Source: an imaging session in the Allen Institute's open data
# Two inhibitory populations take turns in the visual cortex of a mouse that stops working when it runs

When this mouse stopped running, inhibitory activity in its primary visual cortex changed hands. About seven in ten inhibitory neurons, which had been highly active throughout the run, subsided within a few seconds. Some ten seconds later on average, 21 cells scattered through the most superficial layers came on together and stayed active in a series of shared surges. The two populations lay side by side and saw the same pictures, but they followed the animal's state in opposite directions and at different speeds.

The mouse itself kept brisk running and working apart. It had been trained to lick when a picture changed, yet it did not lick once while running briskly. Its inhibitory neurons identified the pictures best during exactly those periods.

## The circuit and the experiment

Cortical inhibitory neurons, or interneurons, divide their labour. Parvalbumin (PV) basket cells inhibit the cell bodies of excitatory neurons, and somatostatin (SST) cells inhibit their dendrites. VIP cells mainly inhibit other interneurons. Neurogliaform cells, common in and just beneath layer 1, release a slow and diffuse form of inhibition. Here the calcium indicator jGCaMP8s was targeted to all of these classes at once. The recording therefore shows how they act together, but it cannot name the class of any cell.

The animal was a male, four and a half months old, at the final stage of training. Eight planes, each about 400 µm wide and lying 42 to 298 µm below the surface, were imaged about 11 times a second for 75 minutes. They yielded 325 well-isolated cell bodies. Activity is given as ΔF/F, the percentage rise in a cell's fluorescence above its baseline, or in standard deviations (SD) of that cell's own signal.

For one hour, one of eight familiar natural images flashed for 250 ms every 750 ms, repeating until another replaced it. A prompt lick after the change earned water. Grey screens came before and after the task, and a 30-second film, shown ten times, closed the session. The mouse was head-fixed on a disc. It ran (above 3 cm/s) for 37% of the task and rested, with the disc almost motionless, for 44%. Most running came in two bouts of about ten minutes, and most rest came after them.

## Running recruits most interneurons and suppresses a few

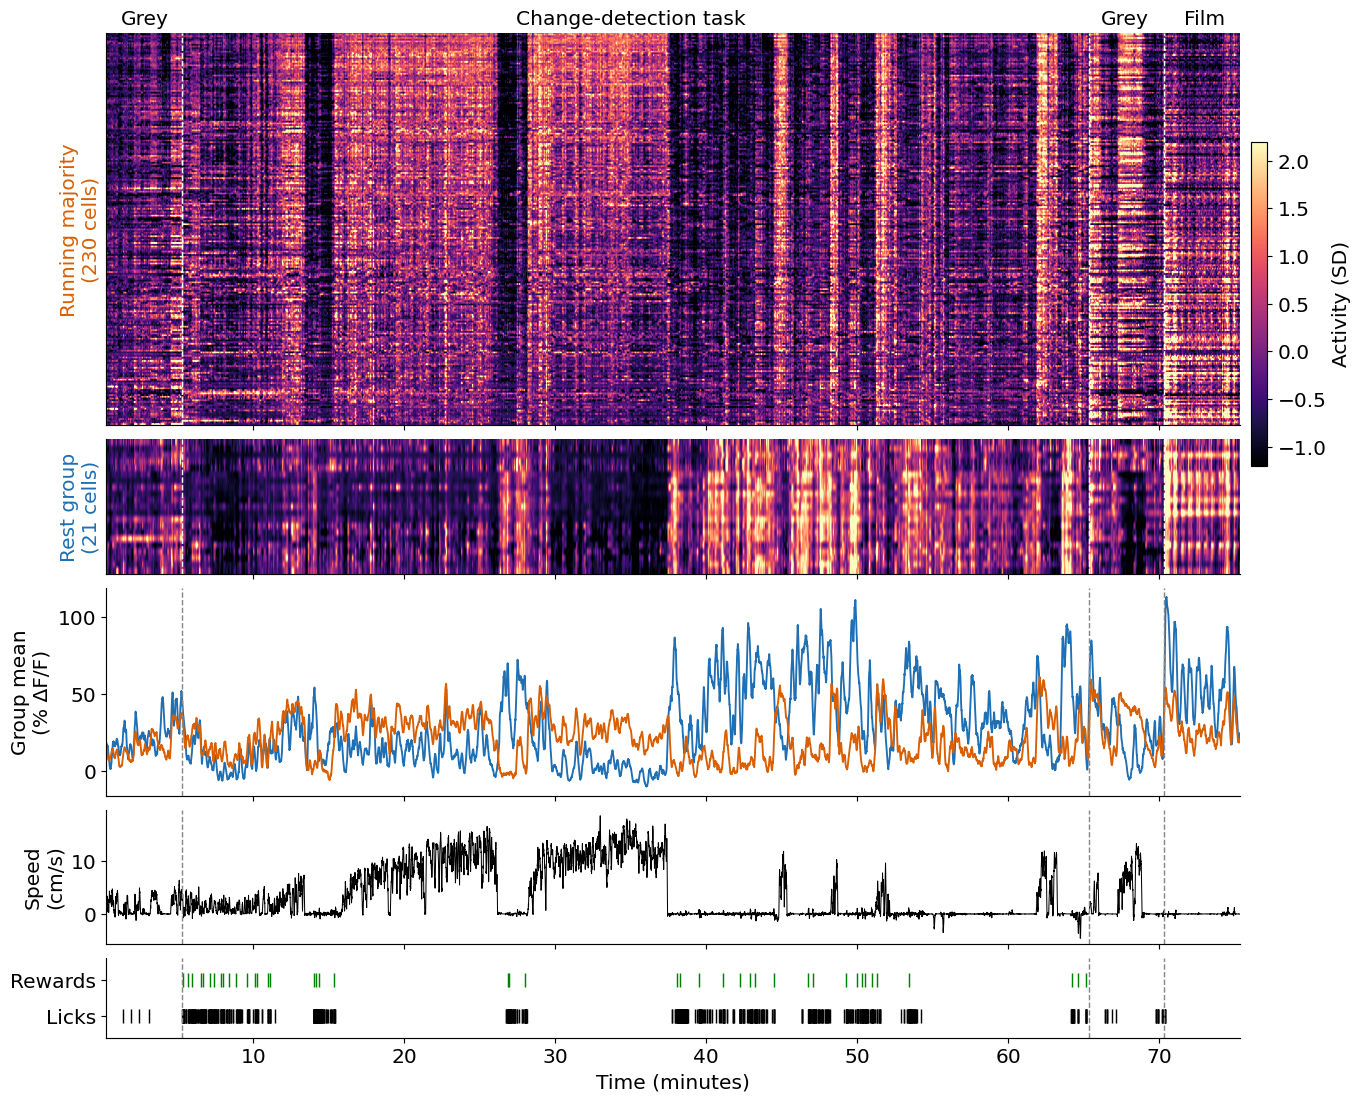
The figure shows the whole session, with one row per cell in the upper panels. Running raised the activity of 230 cells (71%), called here the running majority. Their median activity went from 7% ΔF/F at rest to 26% during running. Another 27 cells (8%) were suppressed, and 68 showed no secure effect.

The suppressed cells fell into two bands of depth. Twenty-one lay between 42 and 162 µm, five or six in each plane, making up 12% of the interneurons there. These form the rest group, whose median activity was 44% at rest and 9% during running. Allowing for time in the session narrows that gap to about 20 percentage points. None of the 86 cells at 186 and 236 µm was securely suppressed. The remaining six lay at 259 and 298 µm and were only loosely correlated with the rest group.

Cells largely kept their preferences. The effect of running in the earlier part of the task predicted its effect in the later part, with a correlation of 0.84 across cells. In front of the final grey screen, with no images, running raised 200 of the 230 majority cells and lowered 18 of the 21 rest cells. Stray light from surrounding tissue cannot explain the suppression, which survived subtracting that light in full.

The rest group was the less constant of the two. Short walks during the opening grey screen lowered only half of its cells. It then stayed nearly quiet through the first six minutes of the task, when the mouse alternated steps with brief pauses. It reached only 18% ΔF/F in the first long pause, against 37–53% in later periods of rest. These cells seem to follow a sustained state more than movement itself.

Other work offers a mechanism. Bugeon and colleagues (Nature, 2022) found that an interneuron's molecular subtype predicts its response to brain state. Subtypes that favour running express more excitatory acetylcholine receptors, and those that favour rest express more inhibitory ones. A single rise in acetylcholine could thus push the two populations seen here in opposite directions.

## The rest group acts as a unit

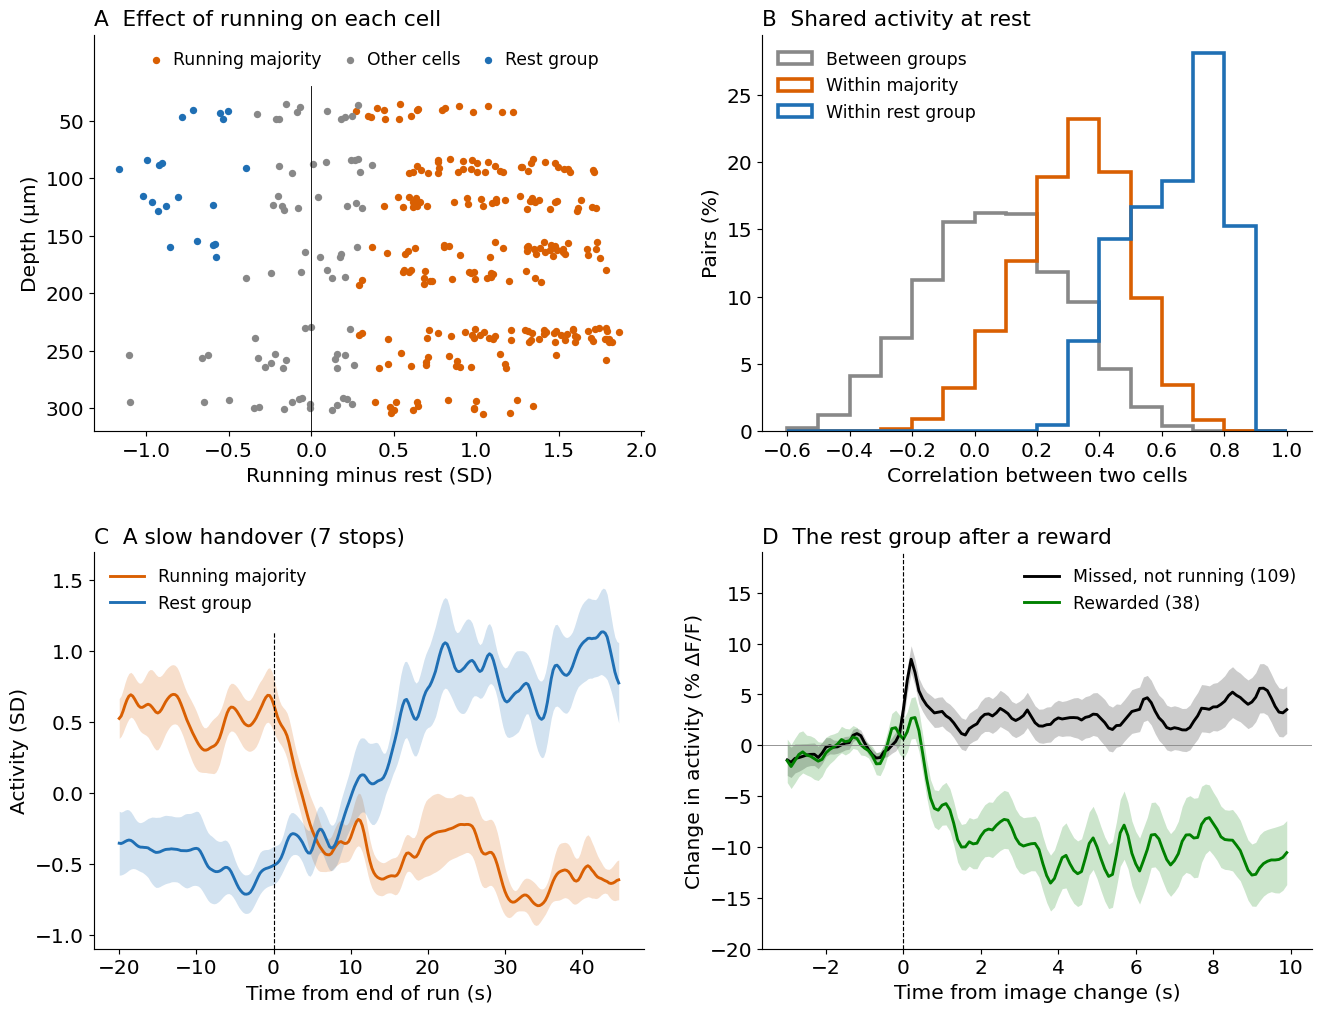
Panel A shows the depth of the rest cells, and panel B shows how closely they cooperate. Within periods of rest, the median correlation between two of them was 0.67, on a timescale of a second or longer. Pairs within the majority reached 0.33, and pairs drawn one from each population only 0.06. Among 1,000 sets of majority cells matched for depth and brightness, none exceeded 0.49, although the cells most strongly driven by running reached about 0.5.

The cooperation spanned the imaged tissue. Rest cells less than 100 µm apart horizontally correlated at 0.77, and those more than 200 µm apart still correlated at 0.58. At rest the group produced about five large surges a minute, each adding at least 30% ΔF/F and typically lasting 1.9 s. More than half of its members rose strongly in a typical surge, compared with about a quarter of the majority. During running, surges fell to 1.5 a minute.

The obvious reading, that the majority simply inhibits the rest group, fits poorly. If that were the whole story, one should fall whenever the other rises. Instead their average activities were nearly independent at rest (correlation 0.13), and during running they rose and fell together (0.81, or about half that without stray light and slow drift). The film activated both at once while the mouse sat still. The rest cells were also clearly visual: all 21 responded more to a changed image than to a repeated one, and they followed the film reliably from one showing to the next.

These cells seem to share excitatory input with their neighbours, while a separate, slower influence sets how strongly they respond. Their identity is a guess. Their depth suits neurogliaform cells, and electrical coupling, which is known to synchronise layer 1 interneurons, could add to their coherence. In the study by Bugeon and colleagues one neurogliaform subtype preferred rest, but so did a superficial VIP type and PV basket cells, which could account for members below layer 1. A 2024 preprint (PMC11247929) found that neurogliaform activity in general rises with locomotion, so at most a subset of that class could belong here.

## The handover takes seconds, and reward partly reverses it

The two populations did not swap at the same moment (panel C, where shading marks the standard error). Averaged over the ends of seven sustained runs in the task, the majority completed half of its fall in about 4 s. The rest group needed about 14 s to complete half of its rise, with an uncertainty of roughly 9 to 17 s. In between, about 5 to 10 s after the stop, both were relatively quiet. Individual stops varied. After two of the seven the rest group showed little sustained rise, and after another it began rising within 2 s, before the majority fell.

The usual delay argues against the cells merely shifting in and out of focus as the animal moves. It is also far too slow for release from fast synaptic inhibition alone. The gradual clearing of a neuromodulator, or a slow decline in arousal, would fit better.

Earning a reward nudged the circuit towards its running configuration (panel D). Between one and six seconds after a correctly reported change, the rest group fell from 38% to 28% ΔF/F. It fell on 28 of the 38 rewarded trials, while the majority rose by about 5 percentage points. The fall persisted on the 26 trials after which the mouse stayed in place. Missed changes produced no fall, and unrewarded bouts of licking produced only a brief dip. Reward may act here through a burst of arousal, although it cannot be separated from the drinking and fidgeting that came with it.

## Inhibitory activity is dense and widely shared

Few of these cells behaved like sparse coders, which stay silent between rare large events. At a typical moment, 32% of them were measurably above their own quiet baseline at rest, and 52% during running. The median skewness of their activity, a measure of how much rare peaks dominate, was only 0.6, and just six cells exceeded 2. Activity was most event-like in layer 1 (1.2) and steadiest below 180 µm (0.4).

One common fluctuation, which moved 95% of cells in the same direction, accounted for 30% of the variance in half-second activity during the task. It was only partly related to running speed (correlation 0.40), and a similar pattern persisted at rest. A second pattern, weighted heavily towards the rest group, accounted for another 13%.

Faster fluctuations that the images did not explain were also shared. Their median pairwise correlation was 0.13 at rest and 0.07 during running, and it barely declined over several hundred micrometres. Running therefore made the cells more active but more independent from moment to moment. This is what would be expected if interneurons pool input from many excitatory neighbours whose collective fluctuations weaken with arousal.

## Most cells respond late to a repeated image

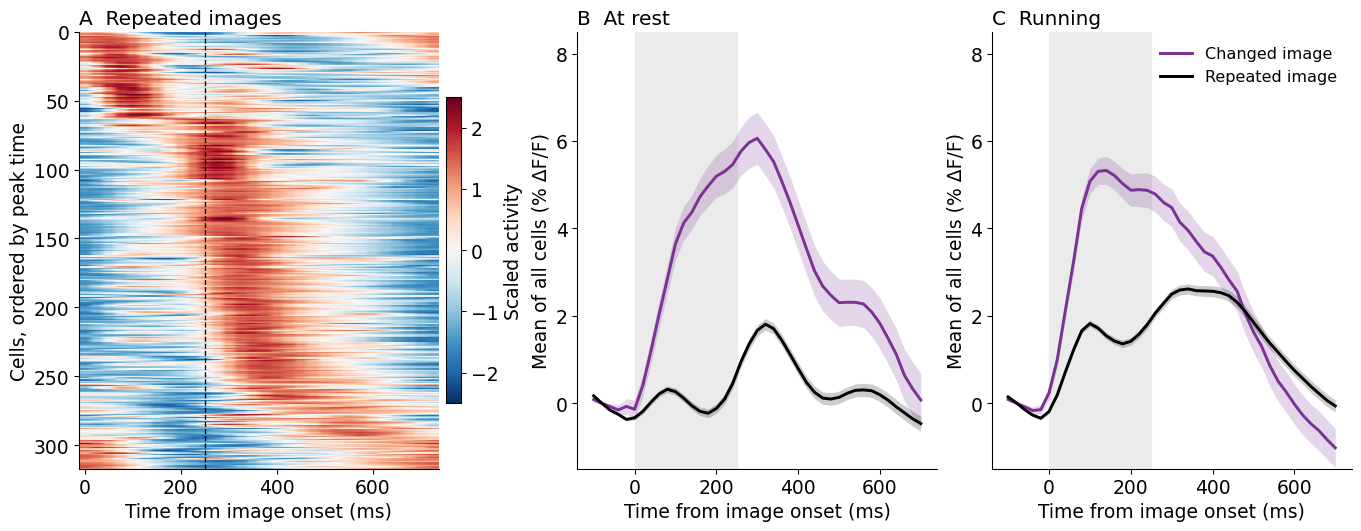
Nearly every cell, 317 of 325, followed the rhythm of the flashes, but at different phases. Panel A orders the cells using half of the repeated flashes and displays the other half. The dashed line there, and the end of the grey band in the other panels, mark the disappearance of the image.

Sixty-five cells peaked early, around 75 ms after onset. A much larger set of 210 reached their calcium peak around 325 ms, just after the image had gone. The other 42 peaked late in the grey interval or as the next image arrived. These assignments agreed between the two halves for 92% of cells. Timing cut across the division by state, since all three kinds occurred in both the majority and the rest group.

The population signal dipped after the early wave and rose again from about 200 ms, while the image was still present. The 210 cells had completed about three quarters of their rise by the time it vanished. The display happened to vary flash length slightly. When a flash lasted 33 ms longer, the late wave in the deeper cells rose along the same path but kept climbing, peaking about 26 ms later (range of uncertainty 10 to 39 ms) and about 30% higher. It is therefore probably a delayed response to the image, which the image's disappearance cuts short.

At rest, a faint third wave followed near 550 ms. That spacing recalls the roughly 5 Hz oscillation that familiar stimuli evoke in mouse visual cortex (PMC8018737), although imaging at this rate can barely resolve such a rhythm. The 42 cells that peak between images resemble VIP cells, which are known to ramp up between familiar images in this task (Garrett and colleagues, eLife, 2020). Two thirds of them lay at 90 to 162 µm, a depth that suits this guess.

## A change triples the response, while running mainly boosts the repeats

A changed image evoked an average rise of 4.5% ΔF/F over the first 400 ms, against 1.5% when the same image was a repeat. In the early wave the difference was fourfold. The change enhanced 205 cells (63%) and reduced only one. These figures come from 256 changes with no licking nearby, so neither licking nor reward produced them. Under the strictest correction for stray light, 155 cells remained enhanced.

Cells in the upper four planes responded about four times as much to a change as to a repeat, and deeper cells 2.4 times as much. This reflects weak superficial responses to repeats, since the change itself drove deeper cells harder (6.0% against 3.5%). Stronger responses may also be why the proportion that distinguished among the images rose from 71% in layer 1 to 95% below 180 µm. Tuning was broad: a typical selective cell gave more than half its best response to three of the eight images.

Running did not simply multiply every response (panels B and C). It doubled the response to repeats, from 0.9% to 1.8%, and strengthened their early wave, which had been nearly absent at rest. The response to a change came earlier but did not grow, averaging 4.4% at rest and 4.2% during running. A change thus stood out about fivefold at rest and little more than twofold during running.

The likely source of the change response is adaptation in the excitatory inputs. Repetition would weaken the pathways carrying one image, while a new image arrives through fresh ones. Running may partly offset that weakening. A ceiling on firing or on the indicator could also limit the largest responses.

## Locomotion sharpens the visual signal, but the running mouse ignores it

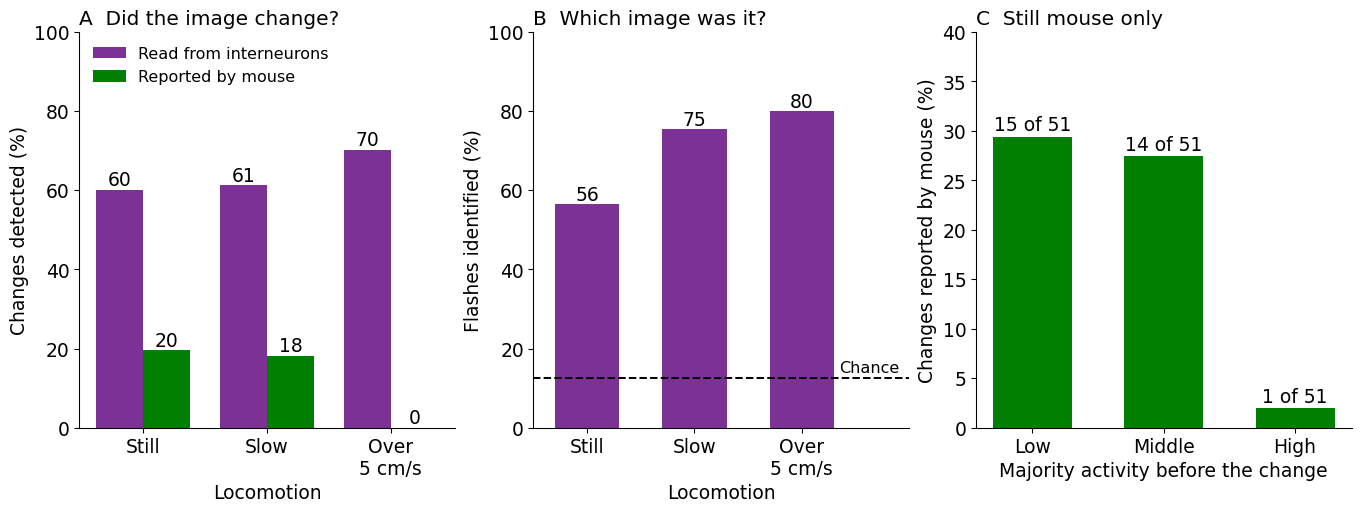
The mouse reported only 38 of 308 changes, with a median delay of about half a second. It had not forgotten the rule: when still, it licked after 20% of changes but only 4% of comparable repeats. Above 5 cm/s, however, it reported none of 111 changes, 101 of which fell in the two long runs. It spent nearly a third of the task at such speeds, and none of its 844 licks during the task fell in that time. It also stopped licking for ten minutes late in the task, mostly while at rest.

The interneurons had no corresponding lapse. A weighted sum of their responses in the first 300 ms, tested on held-out stretches of the session, detected 70% of changes during brisk running and 60% during stillness, with false alarms held at 5% (panel A). Overall discrimination of change from repeat was about equal in the two states. Information about which image was on the screen improved markedly, from 56% correct during stillness to 80% during running, where chance is 12.5% (panel B). The improvement held both early and late in the session. It went with movement more than with neglect of the task: slow walking already gave 75%, and the mouse then reported changes about as often as when still.

Stronger responses to repeats and weaker shared fluctuations probably both contribute to this gain. Whatever stopped the running mouse from responding, it was not a failure of the change to reach visual cortex. The block more likely lay in motivation or in the choice of action.

## A highly active majority predicts a miss even when the mouse is still

The running majority sometimes became active without locomotion, and those moments also went with failure (panel C). Among 153 changes shown to a still mouse, the 51 preceded by the highest majority activity yielded one correct report. The other 102 yielded 29. The relation held after allowing for time in the session, small movements of the disc and time since the last lick (p ≈ 0.01). Mistaken licks to repeats were also about four times rarer at such moments, which suggests a general reluctance to lick.

Neither the rest group nor the size of the sensory response detectably predicted success, although there were only 30 successes to judge by. In the still mouse, a change evoked 4.3% ΔF/F over the first 300 ms on reported trials and 4.5% on missed ones.

Mice can perform best at intermediate arousal and disengage when it is very low or very high (Hulsey and colleagues, Cell Reports, 2024). The majority may be reporting the high end of that range, with running as its most visible sign. Pupil size and facial movement were not available, so that interpretation is a guess, and nothing here shows that inhibition caused the misses.

## What this session leaves open

These observations come from one mouse on one day, with few long runs and few successes, and the groups were drawn from these same data. Within those limits, they show that average inhibition is a poor description of this cortex. Allowing for time in the session, state moved each population by about 20 percentage points of ΔF/F in opposite directions, whereas a changed image moved the average cell by fewer than five. The superficial layers kept an active source of inhibition during sustained rest, supplied by a small and tightly coordinated set of cells. Identifying those cells molecularly would test whether they are a single type, and recording their targets would show what they restrain while the animal sits still.

